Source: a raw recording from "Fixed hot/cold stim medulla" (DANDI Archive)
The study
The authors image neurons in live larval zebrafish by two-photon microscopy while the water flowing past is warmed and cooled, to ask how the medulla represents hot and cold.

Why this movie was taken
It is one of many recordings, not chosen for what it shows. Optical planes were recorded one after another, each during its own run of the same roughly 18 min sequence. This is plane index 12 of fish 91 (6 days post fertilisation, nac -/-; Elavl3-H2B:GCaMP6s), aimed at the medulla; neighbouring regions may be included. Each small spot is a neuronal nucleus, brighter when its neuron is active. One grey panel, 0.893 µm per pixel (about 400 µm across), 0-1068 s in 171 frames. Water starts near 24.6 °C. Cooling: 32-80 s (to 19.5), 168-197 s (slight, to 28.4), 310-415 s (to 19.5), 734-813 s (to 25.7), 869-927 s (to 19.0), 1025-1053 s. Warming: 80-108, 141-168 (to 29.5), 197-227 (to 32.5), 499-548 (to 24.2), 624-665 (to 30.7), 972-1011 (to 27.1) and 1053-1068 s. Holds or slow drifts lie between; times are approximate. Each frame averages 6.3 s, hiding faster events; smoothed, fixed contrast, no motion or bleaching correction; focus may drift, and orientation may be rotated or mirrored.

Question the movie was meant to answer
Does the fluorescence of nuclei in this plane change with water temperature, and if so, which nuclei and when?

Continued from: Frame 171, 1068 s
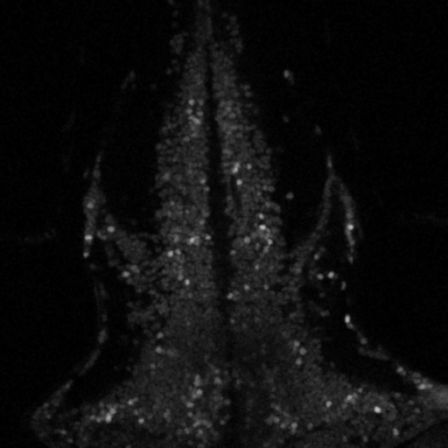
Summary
The larval hindbrain receives skin temperature signals, probably through trigeminal and other somatosensory neurons. H2B-GCaMP6s reports firing as calcium slowly reaches the nucleus. Strong cooling recruited neurons broadly on both sides at 38-82, 346-415 and 880-927 s, with abrupt steps near 20-22 °C at 75, 396-402 and 911 s. Recruitment began within about 15 s from 24.5 °C water, but after some 30 s and near 27.5 °C from hot water. Much of each wave drained when cooling stopped or reversed, suggesting dependence on ongoing cooling or adaptation. A second component lasted through the cold holds, to about 500 and 974 s: strongest in mid-length neurons, including large nuclei, but also in caudal and rostral cells. It fell early in rewarming, with the water still near 19-21 °C. Warming raised two mirrored rostral groups at 157-170, 207-226, 641-666 and 1005-1011 s, joined by mid-length clusters most strongly at 214-226 and 653-672 s; these faded while the water stayed warm. Cold-driven swimming or arousal could contribute to any broad wave.

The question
Yes for populations, partly for single cells. The broad cooling response repeats three times in location and partly in order, and in another plane of this fish, recorded on a separate run, a similar wave peaked at the same times (75, 408 and 917 s), so chance is unlikely. In that plane a movement-blurred burst at 609-622 s, with temperature steady, lit a narrower set of neurons for about two frames, unlike the cold waves, though behaviour was not recorded here. Planes at 25, 496, 867 and 970 s cut nearly the same tissue: about a quarter of 471 nuclei were at least 1.5 times brighter in both cold holds than in both views near 24.5 °C, and very few were dimmer. The mirrored rostral groups are the best warming responders. Elsewhere tuning is not settled, because the focal plane itself drifts with temperature, so hot and cold frames often compare different neurons. Cold could also change indicator brightness or calcium clearance, but dim nuclei changed little during the holds and the waves faded while the water stayed cold. Zebrafish brains also contain neurons that combine temperature and swimming signals (PMC12151342), which this recording cannot separate.

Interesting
1. A mirror-image neuron pair at mid-length is bright at 6-69, 358-421 and, with flickers, 792-898 s. It is dark in hot water and through the cold holds, even in matched planes, and stays dark after rewarming to 24.5 °C. It might prefer mild temperatures reached from warmth, with a memory of recent cold. Confidence is moderate for the cold loss, low for the rest because focus shifts. Volumetric imaging during ramps approaching 24.5 °C from above and below, with tail recording, would test this.

2. Two neurons flanking the midline just rostral to the mid-length band joined late in all three strong coolings, rising at 75, 402-408 and 917 s, outlasting their neighbours, and fading after tens of seconds of steady cold in the two long holds. They might integrate strong cold and then adapt, or be released from inhibition. Confidence is moderate to high for the repeat, low for mechanism. Repeated cold steps of different durations and blocking inhibition would help.

3. Nuclei in the flanking strips are brighter in the cold, at 427 s than at 0 s and in both cold holds than near 24.5 °C in matched planes, and dim within about 20 s of rewarming. These cells, possibly outside the brain, might respond to cold, or the indicator itself might brighten. Confidence is low for the cause. A calcium-insensitive nuclear label and identity markers would separate these.

